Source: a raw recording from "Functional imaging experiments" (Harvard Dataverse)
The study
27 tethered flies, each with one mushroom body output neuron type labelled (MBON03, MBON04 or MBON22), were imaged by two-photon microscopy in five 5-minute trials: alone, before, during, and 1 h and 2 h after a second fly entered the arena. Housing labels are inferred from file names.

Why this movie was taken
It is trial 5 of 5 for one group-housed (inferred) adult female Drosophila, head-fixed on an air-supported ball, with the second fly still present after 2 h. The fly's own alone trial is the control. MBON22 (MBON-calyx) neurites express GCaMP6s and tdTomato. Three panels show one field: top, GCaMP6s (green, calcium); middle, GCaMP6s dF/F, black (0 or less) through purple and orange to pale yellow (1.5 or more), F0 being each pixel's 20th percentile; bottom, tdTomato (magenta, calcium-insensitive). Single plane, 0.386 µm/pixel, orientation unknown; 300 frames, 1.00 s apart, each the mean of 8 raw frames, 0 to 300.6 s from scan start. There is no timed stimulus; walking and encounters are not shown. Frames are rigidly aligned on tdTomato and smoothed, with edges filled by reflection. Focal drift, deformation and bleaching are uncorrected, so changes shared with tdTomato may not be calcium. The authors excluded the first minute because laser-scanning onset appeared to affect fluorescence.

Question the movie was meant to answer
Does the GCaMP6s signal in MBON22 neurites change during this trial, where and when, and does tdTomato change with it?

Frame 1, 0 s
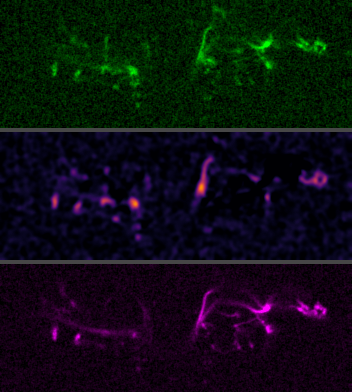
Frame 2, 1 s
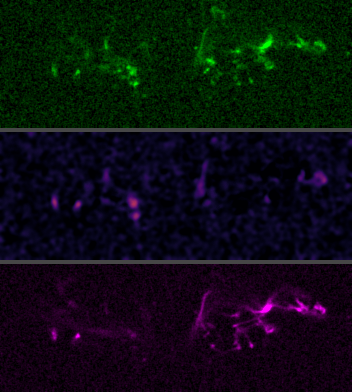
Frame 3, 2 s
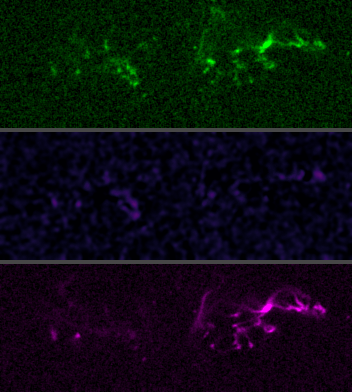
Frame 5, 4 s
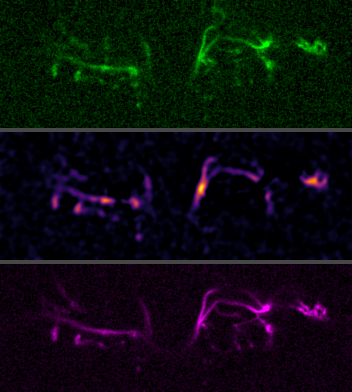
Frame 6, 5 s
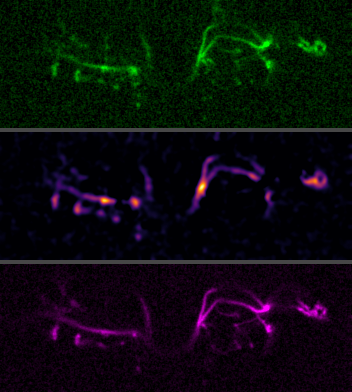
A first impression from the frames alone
A roughly 5 s rhythmic swing of the brain in depth, probably from an internal motor rhythm. Seen: two sets of neurites replace each other repeatedly, with GCaMP6s and tdTomato moving together. In the kymograph both ring edges pulse together at roughly 5 s spacing for much of the trial. The calcium-insensitive partner and the appearance of whole fibres within a second rule out calcium or growth as the main cause. The earlier comparison found a smaller, slower swing (near 8 s) when the fly was alone. Inference: a rhythmic muscle, such as foregut, crop, proboscis or abdominal pumping, moves the brain. If so, the recording contains an unplanned readout of the fly's internal motor state that could itself vary with social condition or time on the ball.

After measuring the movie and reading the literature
A fly's brain bobs rhythmically during imaging
In one head-fixed fly the labelled brain neurites move in and out of focus about every 5 seconds (about every 8 seconds in three of its four other recordings), so most of the apparent calcium flicker in this movie is motion; what moves the brain, the fly's body or the equipment, is untested.

The tests that would identify the mover (frame-matched body video, a dead fly or beads, a muscle block, other flies) could not be run. What follows establishes a motion, not its cause.

The MBON22 arbor in this movie goes in and out of focus. The calcium-insensitive dye alternates between two sections of the arbor, one with long fibres crossing the midline and one with a ring and twigs, and GCaMP follows at r=0.997. One section can replace the other between consecutive frames (100-102). Frames fall along one curved path and both halves of the field move with coherence near 1, as expected for motion along the optical axis.

The rhythm is significant in 4 of 5 movies, all of one fly. Here a 5.1 s peak stands 27.5-fold above a matched noise background; the alone, before and 1 h trials peak near 8 s. The trial in which the second fly was just let in shows none. The test would have found an injected rhythm as large as that trial's own fast fluctuations in 91% of runs, but one half that size only in 51%. The swing was thus slower in the alone trial, as the first reader said; it is smaller there only in image-change units.

A body rhythm is favoured at about 65%. The rate changes between and within trials, and in the 1 h trial the swing stops for about 24 s and restarts. A constantly running machine would not do this; an intermittent one, such as bath suction, could. The near-rigid motion and the return of nearly the same 8 s period leave the apparatus at about 30%. The rates, 7.5-11.7 per minute, straddle the low end of published crop rates, 9-29 per minute, and the 8 s trials fall just below it. That identifies nothing.

Could processing have made it? Rigid alignment acts in-plane and cannot exchange one section for another. One-second averaging could alias a fast rhythm, but would blend the sections, and single frames are clean opposites; some blur remains possible. The per-pixel F0 shapes only the dF/F panel.

For the movie's own question, most of the visible GCaMP change here is shared focus motion: regression on tdTomato and slow time terms cuts its SD from 6.3% to 2.3%. In the other four movies the reduction is weaker and some residual rhythm-band power remains, so a small calcium component is not excluded.

Muscle-driven head motion in fly imaging is known; others glue the proboscis. I found no report of this axial rhythm, but the source paper was not found. A link to social condition rests on one trial per epoch and is untested.

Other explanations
Instrument or environment (air supply, bath level or intermittent suction, stage or room oscillation): ~30%. For: near-rigid motion and recurrence near 8 s. Against: changing rate, one 24 s stop, irregular cycles; an intermittent device could do all of these, and the record does not describe the rig's fluidics. 
Limb, grooming or posture rhythm: inside the 65%; not testable without matched behaviour. 
Aliasing of a faster rhythm (heartbeat, stride) by the 1 s averaging: ~3%. Averaging would blend the sections, yet 101 and 102 are clean opposites. Middle frames are imperfectly fitted as a blend of the extremes (R2 0.86, split-half r 0.997), which favours passage through real intermediate planes but leaves room for some blur. 
Calcium rhythm of MBON22 as the main cause: ~1%. Bleed-through could inflate r=0.997 but would not make whole fibres appear in tdTomato. A small locked calcium part is not excluded: 0.128 Hz is among the top three residual peaks in the alone trial, most simply imperfect depth correction. 
Slow drift alone: rejected for the 5-8 s part, though drift is present too.

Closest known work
Nearest: PMC8846588 (opened): the proboscis is glued in head-fixed imaging to minimise head motion from muscle contractions, and motion was quantified. Same: muscle-driven motion during fly brain imaging is known. Left as new: in the passages read, no 5-8 s axial rhythm that changes rate and stops.
PMC5363830 (opened): adult crop contracts 9-29 times per min with volume. Similar rate; no brain motion.
PMC9411199 (opened) and PMC6197219 (opened): nerve-cord imaging in behaving flies, tdTomato registration of translation and deformation (first), gut displaced or cut. Different tissue, no such rhythm in the passages read.
PMC11813078 (opened): spontaneous proboscis extension in free flies; no brain motion in the passages read.
PMC12214772 (opened): larval brain motion confounds two-photon signals.
PMC7616834 (opened): larval swallowing circuit; agarose embedding to reduce movement artefacts.

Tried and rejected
Recovering in-plane shifts from mirrored edges failed: the best match stayed at 1 pixel, set by smoothing. The after-2h depth templates could not score the alone trial, which lies beyond their range (all clipped); its rhythm comes from its own PC1. A pooled ordering gave band SD 0.025 alone, 0.054 before, 0.022 during, 0.044 after-1h, 0.066 after-2h: image-change units, not micrometres, and no orderly growth. Left/right hysteresis as a sign of tissue deformation: none in after-1h or after-2h. The before trial went the other way, with a lag of 0.083 s (95% 0.027-0.131) and residual autocorrelation 0.39; a similar medial/lateral lag (0.09 s) within one side and slow drift make this unsafe, but some tilt or deformation there is not excluded. Amplitude in micrometres needs a z-stack.

